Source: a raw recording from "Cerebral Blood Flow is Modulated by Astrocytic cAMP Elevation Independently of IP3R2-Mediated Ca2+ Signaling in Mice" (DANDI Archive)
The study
The authors ask whether raising cAMP in mouse cortical astrocytes changes blood vessel diameter, and whether that needs calcium release through IP3R2. The cAMP is made by bPAC, a light-driven enzyme expressed in astrocytes by AAV.

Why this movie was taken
It is one of several 25 ms pulse recordings, from a control for the bPAC mice: male C57BL/6J, about 10 weeks, ketamine-xylazine anaesthesia. The record does not say what, if any, virus it received. Somatosensory cortex is seen from above with a one-photon macroscope. Albumin-mScarlet labels plasma, so surface vessels are bright. Left: fluorescence, fixed contrast. Right: smoothed change from the first 18 s (mid-grey none, white brighter, black dimmer; -5% to +5%). Bright lines on both walls mean widening, dark lines narrowing, one of each movement; slow, even brightening can come from background bleaching. The clip runs 0 to 119.2 s, 0.8 s per frame (four 5 Hz frames averaged), an excerpt of raw frames 231-830 of 1600. The pulse is expected near 19 s, but is not stored or clearly visible. Sideways shifts were corrected and broad brightness changes divided out. Scale not recorded; the view may be rotated or mirrored.

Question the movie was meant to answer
In a control mouse, do vessel width or brightness change around the time of the blue-light pulse, and if so where and when?

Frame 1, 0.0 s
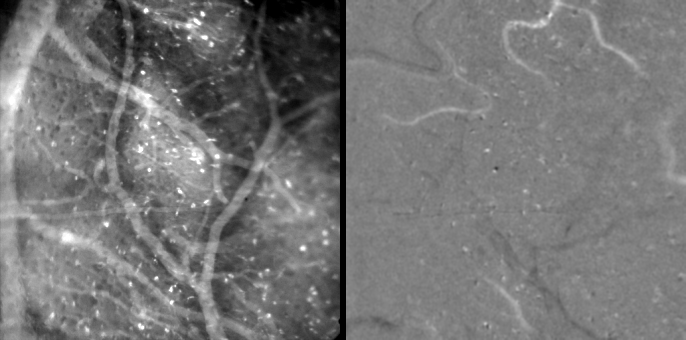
Blood is flowing through the surface vessels of the somatosensory cortex in an anaesthetised mouse, and its albumin-mScarlet-labelled plasma outlines broad trunks and the branches that join them. The wide, smoothly converging trunks are probably pial veins, while the narrower, winding vessels could be arterioles, but flow direction is not visible. The small bright spots are unidentified.

In cortex generally, smooth muscle around arterioles sets their diameter and so local blood supply, while veins change more passively. Astrocyte endfeet cover vessels within the tissue and can influence this tone. The study asks whether astrocytic cAMP does so; this control mouse tests whether blue light, or spontaneous vessel activity, could produce changes without bPAC-made cAMP.

The pulse is still about 19 s away, so the network is at rest, but not perfectly still. Relative to the first 18 s, several thin, tortuous vessels are brighter, while a few others, including part of the converging branches, are slightly dimmer. These signals are mostly single bands following individual vessels rather than paired wall lines, so they may reflect slow spontaneous vasomotion or changes in plasma content. Most of the tissue is near baseline. Similar vessel-by-vessel changes later could not be credited to light on timing alone.

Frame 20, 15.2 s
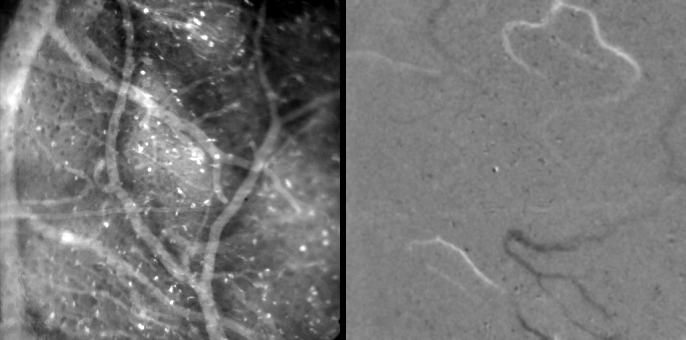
Plasma-rich and plasma-poor stretches of blood are probably passing through the thinner vessels well before the pulse is due. The sharply bent vessel near the large trunk dims at 2.4 s, is about 1.5% brighter at 10.4 s, dips at 14.4 s and has recovered by 15.2 s. The tortuous vessel at the far end of the field alternates on its own schedule. Because branches are out of step, a shared change in illumination or an undersampled heartbeat is unlikely. In the hooked vessel near the converging trunks the signal travels: at 11.2 s its fine branches and its bend are bright, and by 12.0 s the branches have weakened while the outer part has lit up. Movement along the path within 0.8 s fits flowing blood better than muscle relaxing along the whole vessel, though one passage cannot exclude vasomotion.

Both converging trunks and some tributaries show bright paired wall lines at 3.2-4.8 s, and dark ones at 8.0 s on the longer trunk, as fitted trunk width varies by about 2% either way. They may widen and narrow slightly, or share a brief focus shift. A long, straight vessel crossing them shows a faint bright pair at 6.4 s. Any light response must exceed this reversible, roughly few-percent background.

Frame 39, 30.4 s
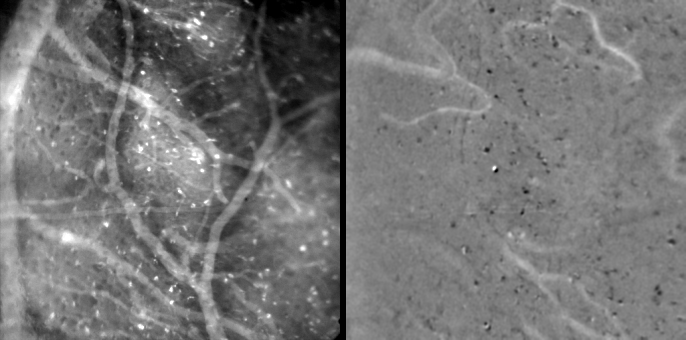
The expected pulse time passes without a shared, lasting vascular response, but one branch brightens soon afterwards. The bent vessel is bright as far as its bend at 20.0 s and along both limbs at 20.8 s, about 2.4% above baseline and its strongest change so far, then is back near baseline by 22.4 s. Its timing makes it the nearest candidate for a light effect. However, it is a single band in one vessel and resembles the smaller peak at 10.4 s, so a chance plasma-rich stretch is the simpler explanation.

The hooked vessel near the converging trunks passes a plasma-poor stretch: its branches and bend are dark at 17.6 s, before the expected pulse, its outer part at 18.4 s, and little remains by 20.0 s. A plasma-rich stretch takes the same route at 26.4-27.2 s, and the winding vessel at the far edge, perhaps its continuation outside the field, peaks at 28.0 s. This repeated order favours moving blood over a change in muscle tone.

The trunks show bright wall lines briefly at 24.0 s, like those at 3.2-4.8 s, but none that last. Many small bright spots in the tissue are fading steadily, without a step near 19 s, so bleaching or slow focus drift explains them better than a light response.

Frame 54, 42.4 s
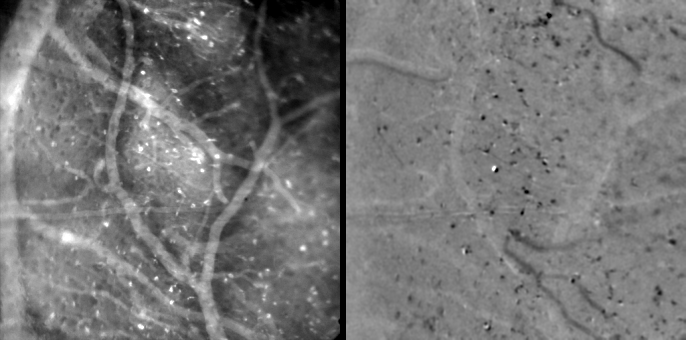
One long, straight, thin vessel that crosses the trunks has probably widened slightly, by roughly 5%. Bright lines flank it at 32.0 s, stay clear from 34.4 to 40.0 s and are weaker by 42.4 s. This signal lasts about 10 s, unlike the brief single bands. Smooth-muscle relaxation could explain it if this is an arteriole. Its straight course also fits a dural vessel, which can be visible through thinned mouse skull (PMC10487464), and there a slight depth shift could mimic widening. It becomes clear about 13 s after the expected pulse, but a fainter pair was already present at 6.4 s, so it cannot be tied to light.

The hooked vessel and its fine branches carry alternating plasma-rich and plasma-poor blood. The branches are bright at 30.4 s; by 31.2 s they have darkened while the outer hook is bright, the bend is dark at 32.0 s and the outer part at 32.8 s. Again, at 40.0 s the branches and bend are dark while the outer half is near baseline, and the outer half darkens at 40.8 s. Since the branches change first, they probably feed the hook, and such converging flow would suit a venule better than an arteriole. The converging trunks brighten faintly without matched wall lines, so they may not have widened.

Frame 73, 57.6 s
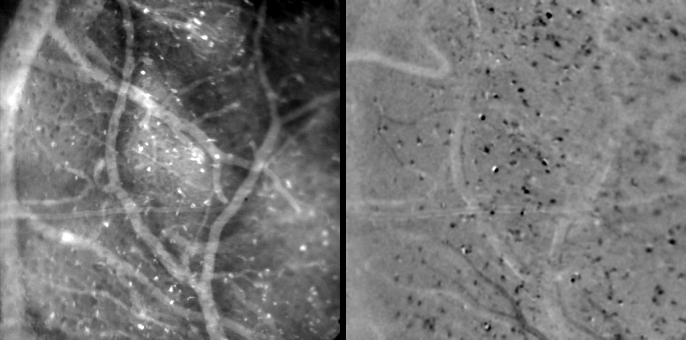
Plasma-rich and cell-rich blood is probably passing through these vessels in changing proportions. At 44.8 s the bent vessel near the large trunk brightens through its bend, together with finer branches beyond it. By 47.2 s it has a bright strip along one side and a dark one along the other, and this pairing returns at 52.8 s between dim phases. Parallel streams or a slight sideways shift could produce it, but uniform widening or narrowing would not.

The two converging trunks also carry narrow dark streaks, apparently inside the lumen, clearest at 44.8 s. In other veins, streams from separate tributaries can run side by side before mixing, so this weakly supports calling these trunks veins.

The long, straight vessel still has paired bright lines at 57.6 s after weakening at times, so my estimate of about 10 s was too short. This fits sustained slight widening or slow depth drift. Nearly 40 s after the expected pulse, no shared response has emerged.

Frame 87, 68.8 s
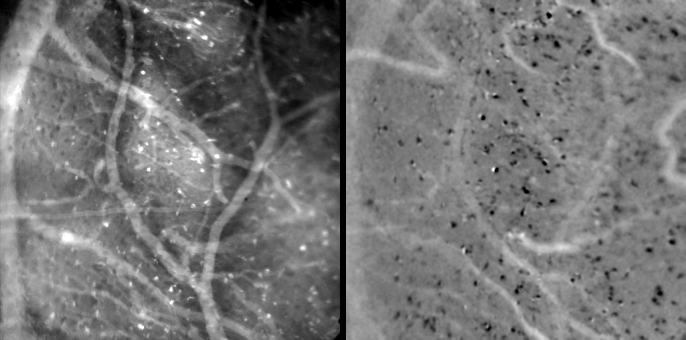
Plasma-rich blood probably reaches the bent vessel along more than one path. A fine, winding vessel that joins it at the bend is dim at 57.6 s and clearly bright by 63.2 s, and both are brightest at 64.8 s. By 66.4 s the fine vessel has weakened, and by 67.2 s the bent one is below baseline, yet the bent vessel is bright again at 68.8 s. Such rapid reversals along joined vessels favour changing plasma content over slow muscle relaxation. The limb of the bent vessel that does not receive the fine vessel brightens most, so the fine vessel cannot be its only source and their shared peak may be coincidence.

The hooked vessel near the converging trunks is dark at 59.2 s. At 68.0 s its fine branches are bright, and at 68.8 s its bend and inner part follow, consistent with plasma-rich blood entering the hook from those branches. Several separate vessels are bright at 68.8 s, but disagreed 1.6 s earlier, about 50 s after the expected pulse, so this is probably chance overlap.

The long, straight vessel's paired lines have faded, so its apparent widening was at least partly reversible, whether true dilation or depth drift.

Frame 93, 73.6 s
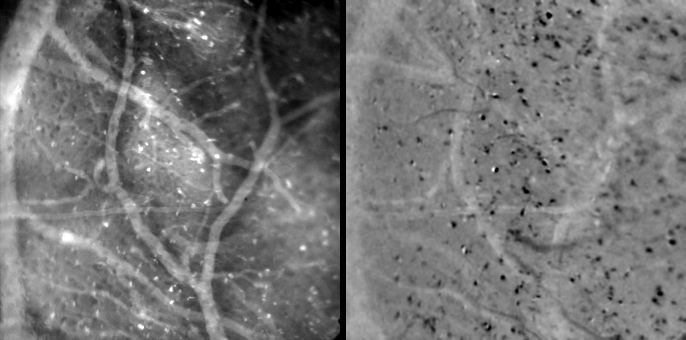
A plasma-rich stretch of blood probably moves outward along the hooked vessel near the converging trunks. Its inner part is brightest at 68.8 s; by 69.6 s that part has dimmed while the outer part has brightened to the field's edge. The winding far-edge vessel peaks at 69.6-70.4 s, as expected if it receives the same blood after a loop outside the field. The band is weak by 70.4 s, and the bend is dark at 73.6 s, as if plasma-poor blood had followed. Earlier stretches took the same route in the same order, which supports outward flow and changing blood composition over muscle relaxation along the whole vessel.

The bent vessel fades separately, after 71.2 s, and a fine vessel near it turns from faintly bright to dark, so the overlap at 68.8 s was brief.

One converging trunk carries adjacent bright and dark streaks from 70.4 s, consistent with unmixed streams in a vein. The long, straight vessel brightens again from 71.2 s, so its signal recurs, though renewed widening is uncertain. Nothing here points to a delayed light response.

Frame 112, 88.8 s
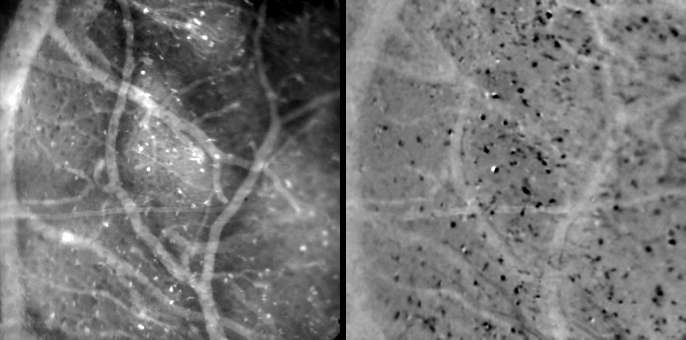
Blood in the hooked vessel near the converging trunks probably becomes rich in red cells and poor in labelled plasma, in stretches that enter through its fine branches. The bend's darkness at 73.6 s reaches the outer part at 74.4 s. After a weaker dimming at 81.6 s, the strongest stretch so far arrives: the branches are darkest at 84.8 s, the bend at 85.6 s (about 3.6% down) and the outer part at 86.4 s, while the winding far-edge vessel dims at 87.2-88.0 s. The inner part is back near baseline by 88.8 s. This orderly delay, about 0.8 s per stage, favours passing blood over a constriction of the whole vessel.

The bent vessel near the large trunk and the tortuous vessel are bright at 81.6-84.0 s while the hooked vessel dims, so one shared change in lighting cannot explain all three. The fine vessel beside the bent one is dark at 84.0 s, so it is not the main source of that plasma. A separate thin vessel flashes along its length at 87.2 s and has faded by 88.0 s.

The trunks look slightly brighter by 88.8 s without clear paired wall lines, so widening is not shown. About 70 s after the expected pulse, nothing points to a light response.

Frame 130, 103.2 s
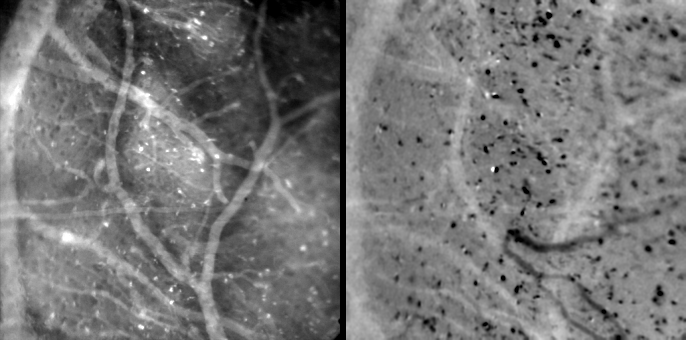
Red-cell-rich, plasma-poor blood probably sweeps repeatedly from the fine branches through the bend and into the hooked vessel. Three stretches pass in this interval. The branches are darkest at 90.4 s, the bend at 91.2 s and the outer hook at 92.0 s. The branches are dark again at 93.6 s, while the first stretch is clearing from the hook; the bend follows at 94.4 s and the outer hook at 95.2 s. After a return to near baseline at 96.0 s, the branches darken by 102.4 s and the bend by 103.2 s, with the outer part only beginning to dim. The same order each time makes the branches tributaries that feed the hook, so this converging vessel is more likely a venule than an arteriole. Uneven red-cell sharing at upstream bifurcations could supply such stretches, as simulated in cortical networks (PMC6750893).

The bent vessel is broadly bright at 96.0 s, but at 100.8 s paired bright lines follow its bend. Slight widening could cause this, as could plasma-rich margins around a cell-rich core; it is gone by 103.2 s. A fine vessel nearby peaks separately at 98.4 s, when the straight vessel's paired lines briefly return.

The trunks' faint, even brightening persists, which could be bleaching of the background. These reversible local changes do not indicate a light response.

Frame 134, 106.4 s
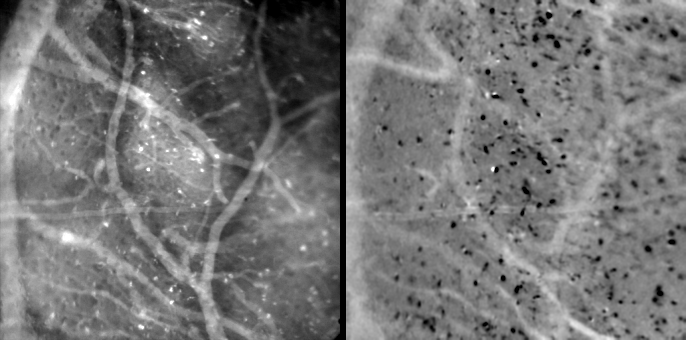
A red-cell-rich, plasma-poor stretch of blood probably leaves the fine branches and runs outward through the hooked vessel. The branches and bend are dark at 103.2 s, and the dimming reaches the field's edge by 104.0 s. At 104.8 s the branches are back to baseline and the bend is clearing while the outer part stays dark, and by 105.6 s little remains except in the far-edge vessel. The branches clear before the bend because the trailing end of the stretch passes them first, so the whole path fits one direction of flow, from branches to hook, better than constriction of the whole vessel. By 106.4 s a bright band fills the same branches, probably plasma-rich blood following.

The bent vessel brightens at 104.0 s, weakens, then brightens through its bend at 106.4 s, and the straight vessel's paired lines return from 104.8 s. These recurring, unsynchronised changes, over 85 s after the expected pulse, still give no sign of a light response.

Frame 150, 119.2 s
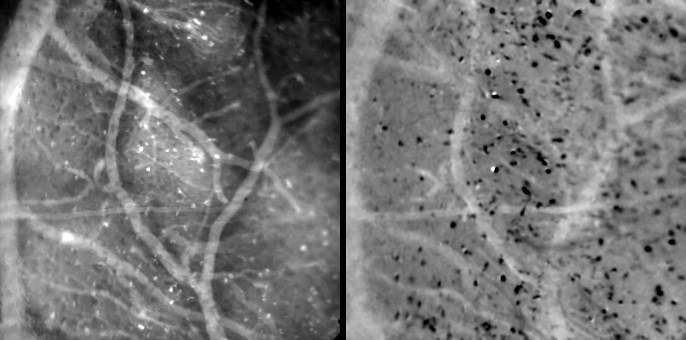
Plasma content probably continues to vary branch by branch until the recording ends, about 100 s after the expected pulse. The plasma-rich stretch in the hooked vessel's branches reaches its bend by 107.2 s and its outer part by 108.0 s, when the winding far-edge vessel also peaks, and it has left the hook by 108.8 s. A plasma-poor stretch follows at 112.0 s, and another bright one passes from the bend to the far-edge vessel between 115.2 and 116.8 s. The bent vessel fades by 110.4 s and brightens only weakly afterwards, while the tortuous vessel darkens briefly at 112.8 and 115.2 s. These short signals, ordered along one path but unsynchronised between paths, fit passing plasma-rich and cell-rich blood better than coordinated changes in muscle tone.

The long, straight vessel now brightens across its width instead of keeping clear paired wall lines, which weakens my earlier case for widening; more plasma or a slight focus drift could contribute. The converging trunks also stay modestly brighter, with internal streaks at 116.8 s but no sustained wall pairs. Their fitted width is up to about 4% above the start in upper stretches but not near the confluence, so background bleaching or focus drift is likelier than general dilation. This control recording therefore shows spontaneous fluctuations and slow drift, but no clear pulse-linked change in diameter or brightness.

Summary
Surface vessels carry albumin-labelled plasma through the somatosensory cortex. The smooth converging trunks are probably veins. In cortex generally, smooth muscle sets arteriole width, while red cells displace labelled plasma and can dim a vessel without narrowing it.

Individual branches brightened and dimmed by roughly 1-4%, often within a second or two, before and after the expected pulse. Separate paths were unsynchronised, but along one path the changes kept an order. In the hooked vessel, signals appeared first in two fine branches, then at the bend, then in the outer part about 1.6 s after the branches, and last in the winding far-edge vessel. Examples ran through at 11.2-12.0, 84.8-88.0 and 102.4-105.6 s. Passing plasma-rich and cell-rich blood explains this better than vasomotion. Because the fine branches feed the wider hook, it is more likely a venule than an arteriole.

The long straight vessel had faint paired bright wall lines at 6.4 s and clearer ones from 32 s, fading and returning until about 105 s, then brightened across its width. The trunks brightened slowly, and this persisted at 119.2 s.

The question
This movie answers partly. I saw no shared or lasting change in brightness or width around 19 s. The nearest brightness change was in the bent vessel at 20.0-21.6 s, peaking about 2.4% above baseline at 20.8 s; it was confined to one vessel, had no wall lines, and was matched at 64.8 s, so it is probably a chance plasma-rich stretch. The hooked vessel was already dark at 17.6 s. Trunk wall lines at 24.0 s were brief and resembled those at 3.2-4.8 s, when fitted width rose by about 2%. The best candidate for widening is the straight vessel at 32.0-42.4 s, roughly 5%, but it began about 13 s late, recurred, had a fainter precursor before the pulse, and could reflect depth drift. Trunk brightening by 119.2 s could be bleaching. Similar branch-by-branch flicker occurs in another control and in a bPAC recording, so it does not need cAMP from bPAC. Small diameter changes could be missed, the pulse time is unconfirmed, and one recording cannot exclude a weak light effect.

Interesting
1. Cell-rich and plasma-rich stretches travel repeatedly from the fine branches through the hooked vessel; the signal in the far-edge vessel lags that at the branch ends by about 2 s. Uneven red-cell sharing at bifurcations, a source of uneven hematocrit in cortical network simulations (PMC6750893), could produce them. Confidence is high that the signal moves in this direction and moderate that it is blood composition; a travelling wall change is less likely. Imaging labelled red cells and plasma together at high speed would show composition, speed and width.

2. Blood from the fine winding vessel seems to stay on one side of the bent vessel it joins: that side of the limb beyond the junction follows the fine vessel, while the other follows the bent vessel's own first limb. This points to two unmixed streams. Narrow streaks in the converging trunks (44.8, 70.4 and 116.8 s) may have the same cause and would support calling them veins. Confidence is moderate for the bent vessel and low for the trunks. Line scans across the lumen, with flow direction measured, would test this.

3. Many small bright spots in the tissue fade steadily from the first seconds to 119.2 s, with no step near 19 s. Their losses differ widely, and few have a bright partner, so sideways movement does not explain them all. They could be cells holding tracer or autofluorescent material that bleaches without renewal, unlike flowing plasma, or spots drifting out of focus. Confidence is low. Varying excitation dose, imaging before tracer injection and staining for perivascular macrophages would separate these possibilities.

